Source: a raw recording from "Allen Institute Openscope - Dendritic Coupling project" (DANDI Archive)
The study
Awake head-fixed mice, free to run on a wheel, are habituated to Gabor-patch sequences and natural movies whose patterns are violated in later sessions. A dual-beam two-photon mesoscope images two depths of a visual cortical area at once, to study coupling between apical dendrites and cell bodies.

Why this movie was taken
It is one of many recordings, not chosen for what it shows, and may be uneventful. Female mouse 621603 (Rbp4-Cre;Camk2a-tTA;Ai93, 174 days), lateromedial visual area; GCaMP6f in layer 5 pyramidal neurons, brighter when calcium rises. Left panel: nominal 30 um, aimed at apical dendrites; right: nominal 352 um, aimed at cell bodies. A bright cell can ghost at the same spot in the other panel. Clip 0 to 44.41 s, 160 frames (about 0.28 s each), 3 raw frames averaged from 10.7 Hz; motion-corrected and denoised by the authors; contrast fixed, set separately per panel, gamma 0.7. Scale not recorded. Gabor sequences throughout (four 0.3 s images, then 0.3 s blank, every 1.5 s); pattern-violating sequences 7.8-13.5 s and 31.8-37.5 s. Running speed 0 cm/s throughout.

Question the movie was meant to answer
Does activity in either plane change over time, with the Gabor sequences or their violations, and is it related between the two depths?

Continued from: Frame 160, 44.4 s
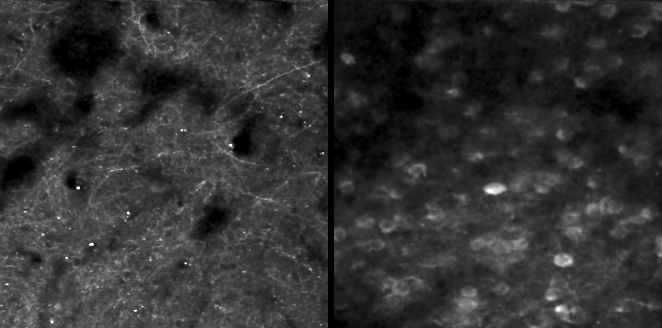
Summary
Layer 5 pyramidal neurons receive mostly local and feedforward input near their cell bodies, while their apical tufts receive feedback from other areas. In other work, back-propagating spikes and dendritic calcium spikes link the two compartments. Here, GCaMP6f showed sparse, brief activity passing between individual cells. The central soma brightened near 1.7, 4.7, 31.8, 40.8 and 42.2 s. The lower-right soma burst near 5.6, 12.6 and 24.6 s, and a lower-left soma near 18.2, 24.0 and 28.8 s. The upper-left soma was active near 5.9, 16.2 and 32.4 s. Most cleared within about one to two seconds, consistent with short spike bursts; the upper-left soma cleared more slowly. A soma with an oblique process fired at 3.6, 6.7, 29.0 and 30.7 s, usually with a changing set of partners. Superficial dendrites produced separate transients near 5.9, 19.6, 32.4, 34.1, 34.9, 35.5, 41.9 and 44.1 s, probably dendritic calcium from local input or back-propagating spikes.

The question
The movie answers this partly. Activity clearly changed over time in both planes. No population response to Gabor sequences or violations was visible: in no frame did more than about 2% of the deep plane rise clearly. Yet onsets in individual deep cells followed the 1.5 s sequence rhythm more tightly than chance, and a clip of the same mouse watching natural movies showed no such rhythm. Different cells preferred different moments: the oblique cell and the lower-right soma just after a sequence start, the central soma late in a sequence. Each skipped most cycles; in other work with this design the mean orientation varies at random between sequences (PMC10192216), which could explain that. No such rhythm was found in the superficial plane, where events were too few to test well. Deep activity was about as frequent in violations as outside them, and two blocks are too few to exclude weak or cell-specific responses.

Coupling is suggested but not proven. Two superficial puncta rose and faded with the upper-left soma in all three of its episodes, starting up to about a frame earlier. The dendritic segments that lit with it at 32.4 s did not light in its other episodes, so they probably belong to another cell. Most somatic bursts lacked a dendritic partner. In V1, many somatic events fade before reaching the tuft, while nearly all tuft events appear in the soma (PMC6974354), so unmatched dendrites here probably belong to cells outside the field or focus.

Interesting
The central soma stays bright and filled, without the dark nucleus of its ring-shaped neighbours, yet brightens further in bursts that start late in a sequence. It may have excess or nuclear indicator, altered health, or high tonic firing. I am confident of the appearance and fairly confident of the timing, not the cause. Nuclear counterstaining, imaging across days and targeted electrophysiology would test this.

A small group including the oblique cell, a right-edge soma and a soma beside the hooked cell fires together about 0.2 to 0.4 s after a sequence start, at 3.6 s and again near 30 s. They may share a preferred location and orientation in the first image, or be connected to each other. The repetition is clear; the cause is a guess. Aligning many trials to each image's orientation would separate these.

The two puncta slightly lead the soma they follow, and one also rises alone near 1.4 and 44 s. They could be spines or small dendritic stretches of that cell, or boutons of a cell sharing its input. The pairing over three episodes is fairly clear; the identity is unknown. Sparse labelling with tracing, and faster imaging from soma to tuft, would test it.

